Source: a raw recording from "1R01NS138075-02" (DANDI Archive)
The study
The authors image neurons of the mouse anterior cingulate cortex (ACC) with a head-mounted one-photon miniscope (Inscopix nVista) while a camera records behaviour in sessions with a mirror. They ask which circuits underlie self-directed behaviour at a mirror and how ACC neurons respond to it.

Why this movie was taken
It is one of several recordings from different mice, collected to relate ACC activity to mirror exposure; this clip was not chosen for its content and may be uneventful. Adult male C57BL/6J mouse ACC11 moves freely in an open box with a mirror on one wall. GCaMP6f brightens as calcium rises in active neurons. Left: fluorescence. Right: the same field minus each pixel's 25th percentile in this clip, so steady brightness is removed. The clip covers 59.65 s, starting 9.9 min into a 45 min recording; 200 frames, each averaging 6 raw frames (about 0.3 s), so fast events are blurred. Contrast is fixed. Scale and orientation are uncertain. The stored movie appears downsampled and background-filtered; dark halos around bright cells are likely artefacts. Motion and bleaching were not corrected for this clip. The behaviour video is not shown and mirror approaches are not marked.

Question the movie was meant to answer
Which ACC cells change calcium, when and where, while the mouse is free to move near a mirror?

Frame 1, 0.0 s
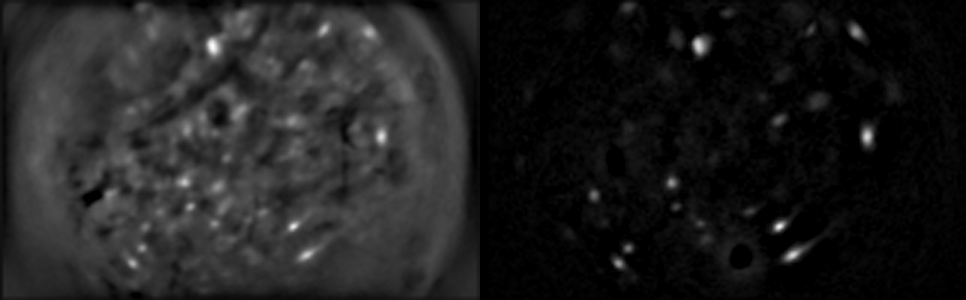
The anterior cingulate cortex is a midline frontal area where excitatory pyramidal cells and local inhibitory interneurons integrate sensory, motor and motivational input. When a neuron fires, calcium enters mainly through voltage-gated channels and binds GCaMP6f, which brightens. Pumps and exchangers then clear the calcium, so the signal fades over a few hundred milliseconds in many cortical cells, though the rate varies widely between cells (half-decay 350 ± 300 ms with viral GCaMP6f in visual cortex; PMC4177405). The recording probes which cells become active while the mouse moves near a mirror, but without behaviour marks no transient can be tied to looking at the reflection.

At this moment a small, scattered subset of neurons holds calcium above its own baseline: roughly a dozen compact, soma-like spots survive baseline subtraction, strongest near the upper edge, along the right side and at the lower right. Many other bright spots in the raw field vanish there, so those cells are near baseline rather than necessarily silent. The dark branching bands are probably blood vessels absorbing light. Elongated signals at the lower right may include proximal dendrites, or cells stretched by lens-edge optics. Two patches, one round and low in the field, one beside the left vessels, sit below their surroundings after subtraction; probably a cell at each is less active now than for most of the clip.

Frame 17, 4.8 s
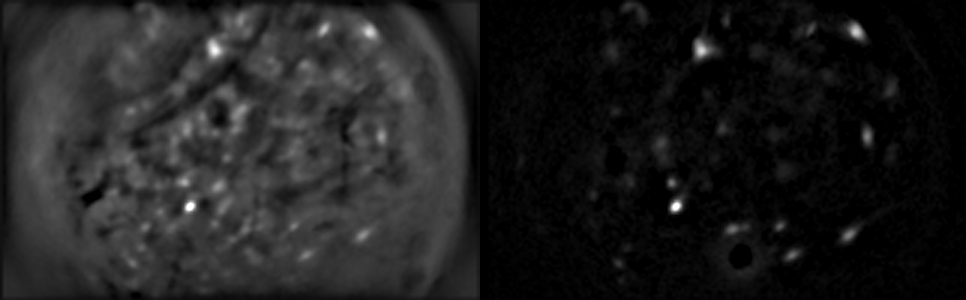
The active subset turns over, partly cell by cell and partly in small groups. Just below a neuron that stays active but slowly fades, a second soma starts near baseline, rises by 3.3 s and is among the brightest cells by 4.8 s. A climb lasting well over a second probably reflects continued or repeated bursts, with calcium entering faster than pumps and exchangers remove it. Two separated upper-edge neurons, dimming until 3.3 s, climb again from about 3.6-3.9 s, so three distant cells rise within about a second.

The two elongated lower-right cells and the strong cell at the right side dim over several seconds. This is slower than typical GCaMP6f decay, so either their firing tapers off or these cells clear calcium slowly; dimming alone cannot separate the two. Meanwhile another elongated cell farther right brightens from about 3 s. Two central cells light up only briefly, near 1.5 s and 3.3 s, and an upper-right cell flares at 1.5 s then fades. Neighbours with opposite time courses argue against a shared motion or focus change as the main cause. The round low patch is unchanged, so any cell there remains quiet.

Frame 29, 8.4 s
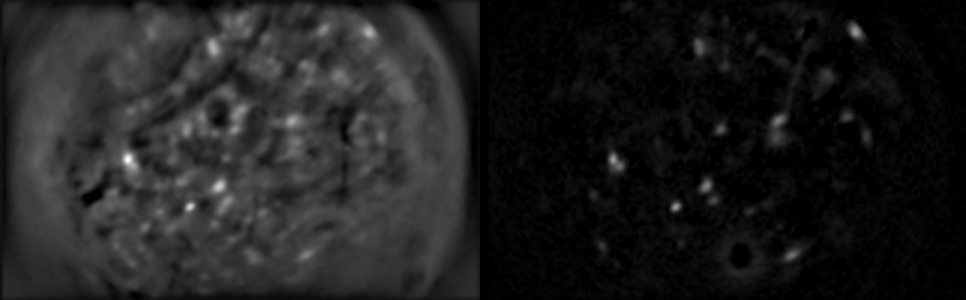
Activity passes to a new set of neurons while earlier ones wind down. The brightest soma stays high until about 7.2 s, then dims markedly by 8.4 s as clearance overtakes calcium entry, probably because its bursting has slackened. Its weaker partner just above has already faded to baseline, and the large upper cell and the elongated cell at the far lower right also decline.

Meanwhile the sub-baseline patch beside the left vessels fills between 5.4 and 6.0 s, so a quiet neuron there begins to fire. By 7.2 s a cell touching it on its lower side is active, and by 8.4 s the first cell is the brighter of the two. Near the fading bright soma, two closely spaced cells take turns: one is active at 7.2 s, the other at 7.8 s, and both at 8.4 s. Their staggered timing suggests separate firing despite proximity.

By 8.4 s a central pair of somata brightens beneath a thin straight line, fainter at 7.8 s. This is probably a dendrite filling with calcium as its cell fires, though brightness shifting along a vessel edge could look similar. No population-wide surge accompanies the turnover.

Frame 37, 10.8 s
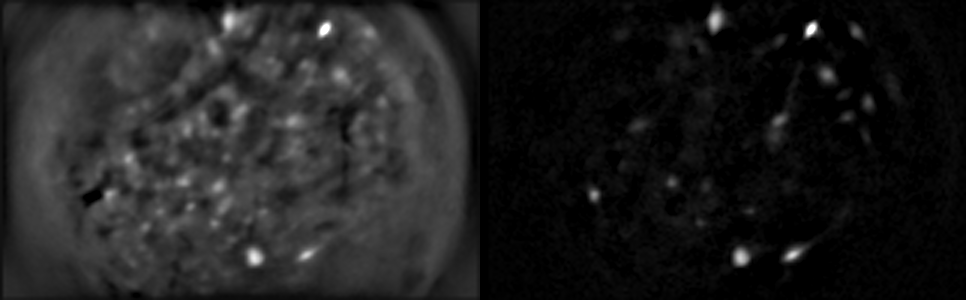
Activity now recruits neurons at the field's edges while the left and central group winds down. The round low patch, still below baseline at 9.3 s, reaches it at 9.6 s and is a bright soma by 9.9 s, still climbing at 10.8 s. This confirms a neuron lay there and supports the earlier reading that its quiet was temporary. Its steep onset followed by a sustained climb suggests a burst that kept adding calcium. An upper-right cell brightens from about 9.3-9.6 s, and another at the upper edge from about 10.5 s, so onsets are staggered.

Several neighbouring upper-right cells are raised by 9.3 s, possibly through shared input, though one-photon light scatter could add apparent synchrony. The elongated lower-right cell brightens with a thin tail, probably its dendrite. In the central pair, the upper soma and the line fade together by 9.6 s and return together by 10.8 s, while the broader lower soma stays faintly raised throughout. The two are therefore probably separate neurons, and the line probably a dendrite of the upper one.

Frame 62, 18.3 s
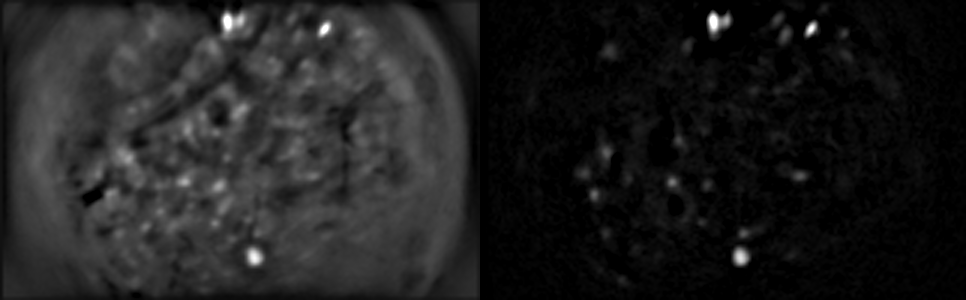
The network now combines a few long-lasting responders with many brief ones. The low round neuron peaks around 12-13 s and, despite partial dimming, is still bright at 18.3 s, so repeated firing probably keeps replenishing its calcium. Two separated upper-edge neurons dim until about 15 s, then recover by 17.1 s. This suggests a second firing episode, possibly driven by shared input, though two cells cannot establish that. A close neighbour of the left one is active at 12.0 s and again at 18.3 s, and another upper-edge cell nearby is active only around 14-16 s.

By contrast, a small lower-central neuron peaks near 13 s and is much dimmer by 15.9 s, while the elongated lower-right cell fades and the upper-right group disperses. By 18.3 s several left-side cells are raised. The lower-central soma that was brightest near 5 s is now below its baseline, so it has fallen quiet.

The central pair separates again: the upper soma is nearly missing at 15.9 s while the broader lower one persists. The upper soma flickers in brief transients and the line is nearly gone by 12.0 s as one of them ends, then returns faintly with the next at 13.5-13.8 s. That loosely supports the dendrite reading, since thin processes generally clear calcium faster than somata.

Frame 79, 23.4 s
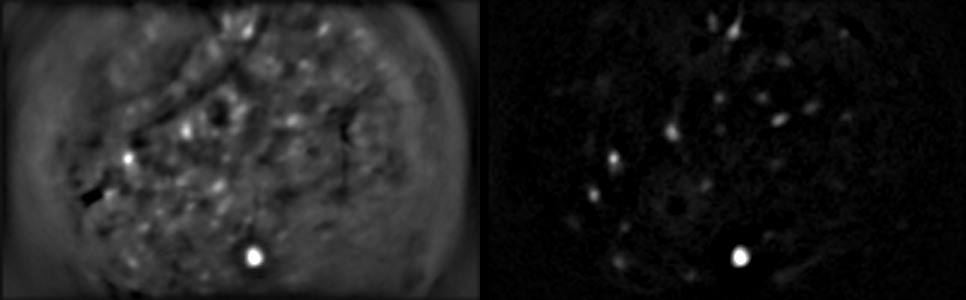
Activity moves from the upper edge into the left and central field, while the low round neuron stays active throughout. The two upper-edge neurons dim gradually, the right one reaching near baseline by about 22.5 s, so their second firing episode is winding down. The round neuron holds a lower plateau, then brightens again by 23.4 s, which suggests renewed bursting on top of calcium not yet cleared.

Two neighbouring somata just right of the round dark spot rise together from about 21.0 s and peak together near 21.9 s, a joint response that fits shared input. Beside the left vessels, one soma rises by 20.1 s. At 21.6 s it shares the signal with a touching neighbour, which dominates by 22.5 s. Centrally, one cell peaks near 21.0 s and fades as another just beside it climbs to 23.4 s. These handoffs go in different directions while nearby somata hold position, favouring separate neurons over tissue shift.

Elongated right-side cells respond only briefly, around 21.0-21.6 s. The newly bright central cell has a thin process above it, possibly its dendrite; a faint band there at 22.5 s keeps a vessel-edge effect possible.

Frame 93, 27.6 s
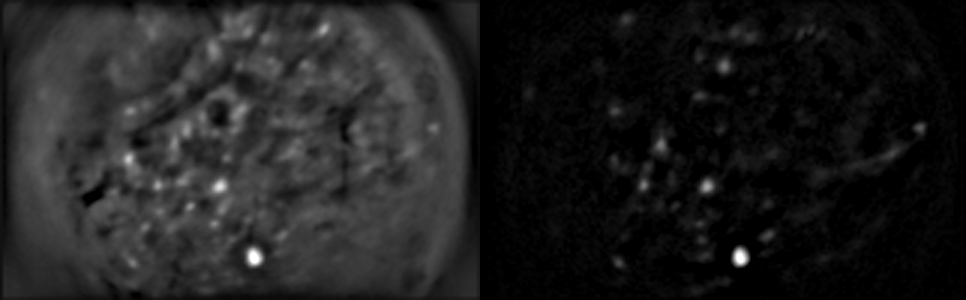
The active set turns over again, from a few strong neurons to many weaker ones. The low round neuron stays at the recording's display ceiling until the end of this interval, so it holds high calcium, probably through continued firing, but its fluctuations are hidden. The two left-side somata and the bright central cell decline over about 2 s, so their firing is probably slackening. The upper-left soma of this group rises again at 27.0 s, then fades by 27.6 s. By then a triangular soma just beside the old central cell has become active; nearby cells have not moved, so it is probably a separate neuron.

Near the upper vessel, one soma jumps up by 24.9 s and slowly fades. A close neighbour appears by 26.1 s and climbs to 27.6 s, another staggered handoff.

At the far right, a soma-like spot and long, thin strands running inward appear together between 26.1 and 27.0 s and strengthen together to about 27.3 s. Probably calcium enters a neuron and its dendrites during a burst. By 27.6 s the strands have partly faded. Sideways tissue displacement stays far below a soma's width, so movement is a weaker explanation, though a small focus change is possible.

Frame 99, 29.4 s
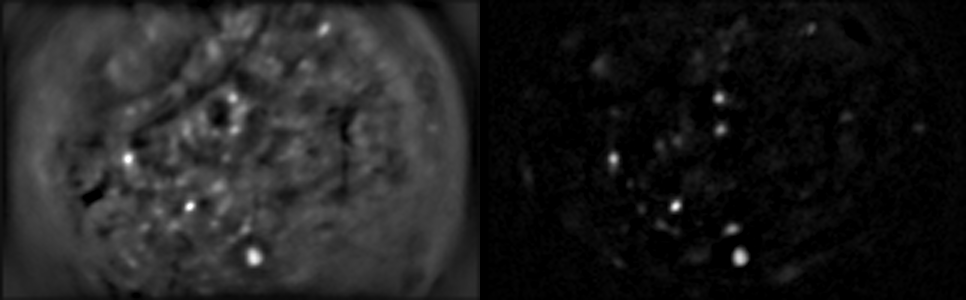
A new set of neurons switches on nearly together, which differs from the earlier one-by-one handoffs. The central cell and the triangular soma fade from about 28.2 s. By 28.5 s calcium is rising in five separated cells: two beside the round dark spot, one by the left vessels, a small lower-central soma, and an elongated cell just above the low round neuron. Most keep climbing to about 29.1 s, and the lower-central and left cells are still rising at 29.4 s, so continued bursts are likely. The dark-spot pair also rose together near 21 s, so shared input to those two is plausible. For the whole group of five, coincidence cannot be excluded, because so many cells switch on each second.

The round neuron holds its position and dims only modestly, so its firing is probably slackening while calcium remains high.

The far-right strands fade over about a second and are nearly gone by 28.5 s, leaving a faint curved outline while the soma-like spot lingers. They dim in place and faster than the soma, as expected of thin dendrites, which generally clear calcium sooner.

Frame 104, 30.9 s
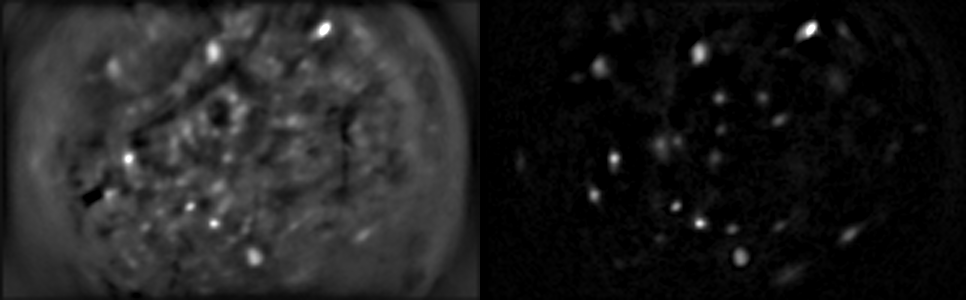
The network recruits another, wider set of neurons while the group that switched on together near 28.5 s winds down. In that group, the two cells beside the round dark spot, the lower-central soma and the elongated cell above the low round neuron dim over about 1 s; the left-vessel cell stays bright longer. They fade at different rates while staying compact and in place, which weakens the focus-change explanation for their shared onset.

The right upper-edge neuron climbs steadily from 29.7 s, and an upper neuron to its left follows from about 30.0 s, both still rising at 30.9 s, so sustained bursting is likely. The right one also rose around 10 and 17 s, but its left companion then was a different cell, about two soma widths away. Their joint rise is therefore not a repeat of the earlier pairing.

Other onsets are staggered: a far-left soma by 30.0 s, a second lower-central soma and an elongated right-side cell by 30.3 s, and central cells by 30.6 s. One of these, below the dark-spot pair, is already fading at 30.9 s, suggesting only brief firing.

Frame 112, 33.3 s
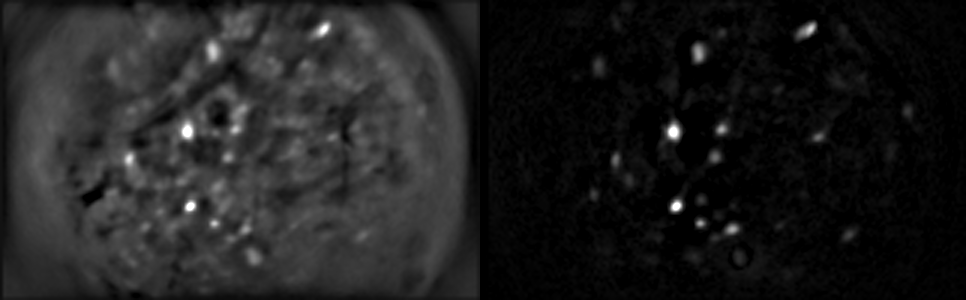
Activity concentrates in two strongly driven neurons while the previous set winds down. A soma beside the round dark spot emerges by 31.8 s and climbs without pause to become one of the brightest cells at 33.3 s, so repeated firing is probably adding calcium faster than it is cleared. A broad, dim patch touching it leads at 30.9-31.5 s, then fades as the soma grows. It is probably a deeper, out-of-focus cell or neuropil with its own time course.

Lower down, the first lower-central soma, which had dimmed by 30.9 s, brightens again from 31.5 s and is strong at 33.3 s. The second peaks near 31.5 s and then loses more than half its signal, so drive passes back from the second to the first. A thin process extends from the brightening soma by 33.0 s, possibly its dendrite. The elongated cell above the round neuron climbs again from 31.8 s, suggesting renewed firing.

The round neuron fades nearly to baseline, closing over 20 s of raised calcium. Its smooth dimming in place could reflect dwindling firing or simply slow clearance after firing stopped. Both upper-edge neurons have passed their peaks.

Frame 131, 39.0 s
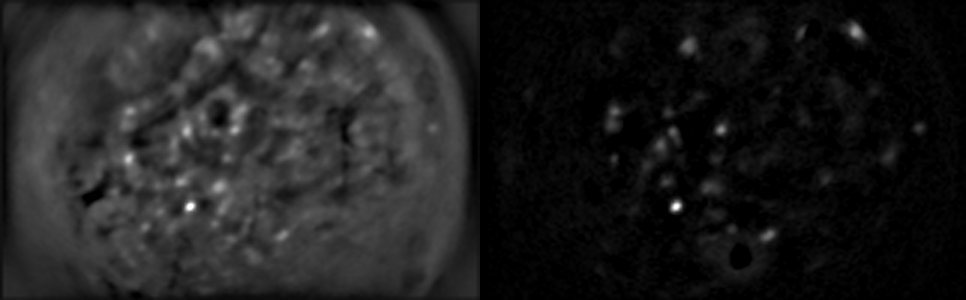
Drive shifts from the bright soma beside the round dark spot to its neighbours, while one lower-central neuron fires on. The soma passes its peak by about 34 s and dims steadily. By 37.2 s a touching cell is active below it, another appears above by 37.8 s, and a third lies to the lower left at 39.0 s, so a local cluster probably takes turns. The lower-central soma stays bright throughout, consistent with repeated bursts.

The right upper-edge neuron brightens again by 36.0 s, then fades as its neighbour farther right climbs from about 37.2 s. Two left-vessel somata rise together; the lower peaks near 37.2 s and fades first. The low round neuron falls below baseline and stays quiet.

At the far right, a soma and a long inward process light up at 35.1-36.0 s along the same path as at 26-28 s. The process disappears by 37.2 s while the soma lingers. The repeated joint onset on one path supports the dendrite reading, since thin processes generally clear calcium faster, though a small focus change cannot be excluded.

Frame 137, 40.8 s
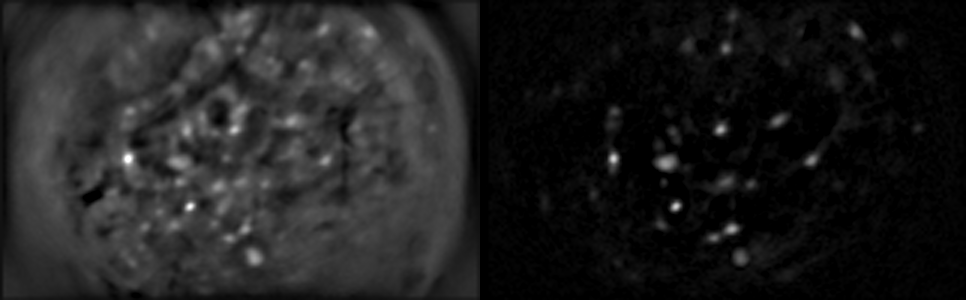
Activity passes from the upper edge and the patch left of the round dark spot to cells lower and farther right, and the low round neuron fires again. It stays below baseline through 40.2 s, reaches it at 40.5 s and is a bright soma by 40.8 s, repeating its earlier switch from quiet to steep onset, so a new burst is probably beginning.

Local handoffs continue. As the elongated patch below left of the dark spot fades, a broad soma touching it appears at 39.9 s and strengthens. A central cell peaks near 39.3 s, then the signal passes to its right-hand neighbour. By the left vessels, the upper soma dims while one below climbs steadily. The persistent lower-central soma dims only modestly, suggesting continued firing.

Two right-side cells are bright by 40.8 s, one abruptly, with a faint curved strand beside it. That may be a dendrite, but its sudden appearance could also reflect slight movement.

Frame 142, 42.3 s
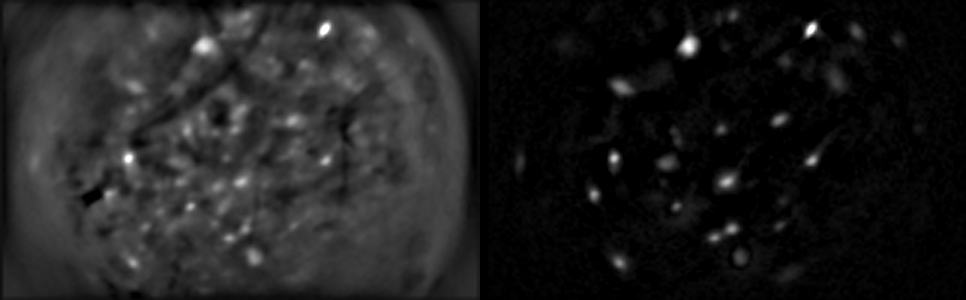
The network widens again: a new set of neurons comes on from the upper edge to the lower left, while several earlier responders wind down. Two upper-edge neurons climb together. The left is faintly raised at 40.8 s; the right starts below baseline and appears by 41.1 s. The right one is the neuron that rose near 10, 17 and 31 s, but its companion is a third cell, touching the one active near 31 s. The same pair is thus not recurring, so these joint rises give no special evidence of fixed shared input. Other onsets are staggered: one soma below the left-vessel cell by 41.1 s, a lower-left soma by 41.4 s and an upper-left cell by 41.7 s. A central cell climbs throughout, probably by repeated firing.

The persistent lower-central soma fades, ending about thirteen seconds of raised calcium since its onset near 28.5 s. The low round neuron also dims but stays above baseline, so its new burst was brief, unlike its earlier sustained response.

The right-side soma peaks near 41.4 s with its strand attached, and the strand stays in place and dims with the soma. This favours a calcium-filled dendrite, though a slight focus change remains possible.

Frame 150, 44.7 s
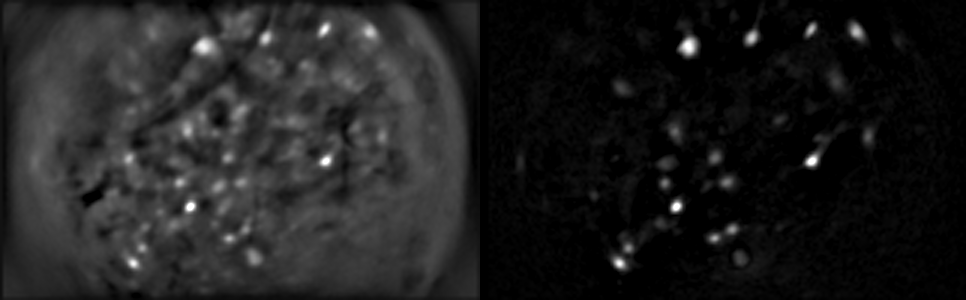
Activity reaches its broadest and strongest point of the clip so far, near 44.4 s, with about twice as many clearly raised cells as in most earlier seconds. It builds in staggered steps toward the upper edge, centre and lower left, while both left-vessel somata sink almost to baseline, consistent with their firing having ceased. In the centre, a small soma appears at 42.6 s and peaks near 43.2 s. As it dims, another just below it brightens from 43.8 s and stays high, a handoff between close neighbours. The earlier central cell fades while a soma above it emerges by 44.4 s.

At the upper edge, the left neuron stays strong as the right dims, so they do not keep in step. A neuron between them comes on from 43.5 s with a thin process, probably its dendrite, although a vessel edge lies alongside, and the one farthest right climbs again to 44.4 s.

The right-side soma re-brightens, suggesting renewed bursting. Its strand brightens with it and spreads toward a newly active cell, so part may belong to another neuron. A neighbour also joins the lower-left soma by 44.7 s. A faint beaded line then runs between that pair and the newly bright central soma, possibly a process filling as these cells fire.

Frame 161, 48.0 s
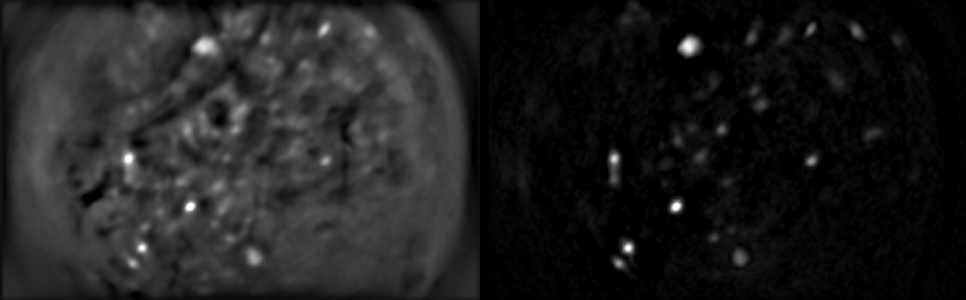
Activity contracts from its broad maximum to fewer strongly driven neurons as most of the upper edge, right side and centre winds down. The small soma that came on at 43.8 s barely changes through 48.0 s, so repeated firing probably keeps replacing the calcium it clears. The large left upper-edge neuron also stays bright while its neighbours to the right dim gradually.

Beside the left vessels, the upper soma, near baseline at 44.7 s, is clear again by 46.8 s, so its earlier fall was a pause. A soma directly below it joins by 47.4 s. This is a different cell from the lower one that had been active near 42 s, which stays quiet. In the lower-left pair the first soma fades as its neighbour, weak again by 46.8 s, becomes the brighter, another handoff. A central cell is active only from about 45.9 s, already past its peak by 48.0 s, while both lower-central somata nearly disappear.

The right-side soma dips at 45.9 s, recovers by 46.5 s, then declines, probably after one more burst. Its strand weakens at 45.9 s, returns at 46.2 s and is lost by 47.4 s. The strand thus repeats the soma's own dip and recovery, which favours dendritic calcium over movement.

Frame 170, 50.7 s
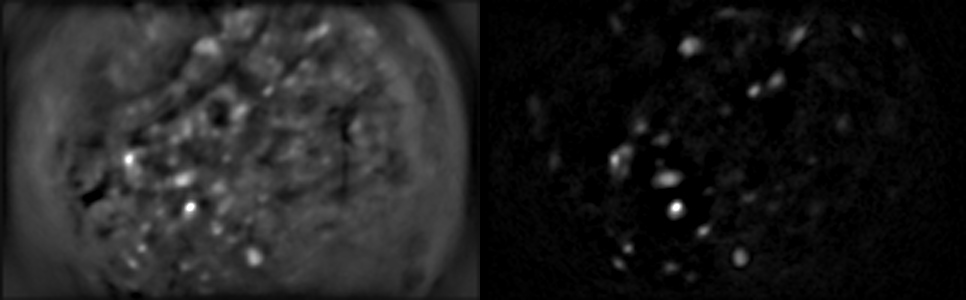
Activity shifts toward the left and centre as the lower-left pair and large upper-edge neuron wind down. Both lower-left somata lose most of their signal over about 2 s, consistent with slackening firing, while the small soma active since 43.8 s stays bright, probably through repeated bursts. Just above it, a broad soma emerges by 49.8 s and strengthens to 50.7 s, so calcium entry is outpacing clearance in a separate, closely placed neuron.

Other cells respond more briefly. A soma in the left-central group peaks around 48.6-48.9 s and then weakens, while a right-side neuron is active near 49.2-49.8 s before fading. Right of the round dark spot, one soma climbs to about 50 s, and a neighbour becomes distinct by 50.7 s.

By then, the lower of the two left-vessel somata has faded and a broad patch beside the upper soma has appeared. The low round neuron keeps a moderate, slightly fluctuating signal across its whole soma, so it probably fires on at a lower rate.

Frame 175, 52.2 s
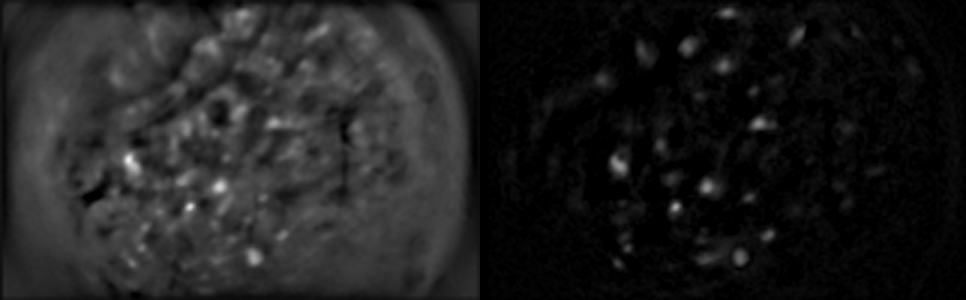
Drive passes from two strong lower-central neurons to a neighbour and a staggered set of cells toward the upper edge. The small soma active since 43.8 s holds until about 51.3 s, then dims, and the broad soma above it fades even earlier. Both decline over about a second, so firing is probably tapering off and clearance is overtaking calcium entry. Meanwhile a soma just to their right, barely raised at 50.7 s, strengthens in steps and is among the brightest by 52.2 s. The fading small soma keeps its position, so this handoff is unlikely to be tissue shift.

Beside the left vessels, the signal passes from the upper soma to its lower neighbour by about 51.6 s, another exchange within that cluster. The two somata right of the round dark spot wane as a cell below them appears at 51.6 s. Its signal spreads along its length at 51.9 s, then concentrates, so two touching cells may contribute. Upper-left somata emerge around 51.3-51.6 s, and one nearer the centre follows by 51.9 s. The low round neuron changes little.

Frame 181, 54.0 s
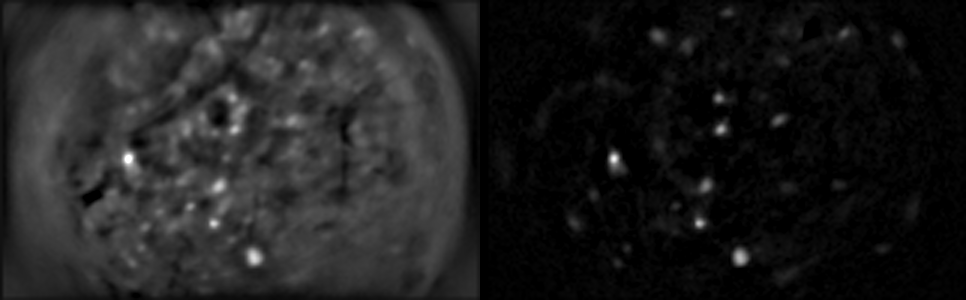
Activity drops across much of the field, then rebuilds in a smaller set of neurons. Between 52.2 and 53.1 s, the upper-left somata, the lower-central neuron that had just taken over and several weaker cells fade, completing a decline under way since about 50 s. Firing probably slackened in many cells, although a slight focus change could add to so broad a decline.

Against this trend, the two somata right of the round dark spot appear by 52.8 s and climb together to about 53.7 s. The same two rose together near 21 and 28.5 s, which makes shared input more plausible for this pair. Beside the left vessels, the signal returns from the lower to the upper soma, now the brightest cell, so this pair keeps alternating. A small lower-central soma rises from 53.1 s as its neighbour, active since 43.8 s, nearly reaches baseline.

The low round neuron stays dim until 53.7 s, then fills abruptly by 54.0 s, another steep onset, consistent with a new burst. The lower-central soma that had faded also reappears, either firing again or overlapped by another cell.

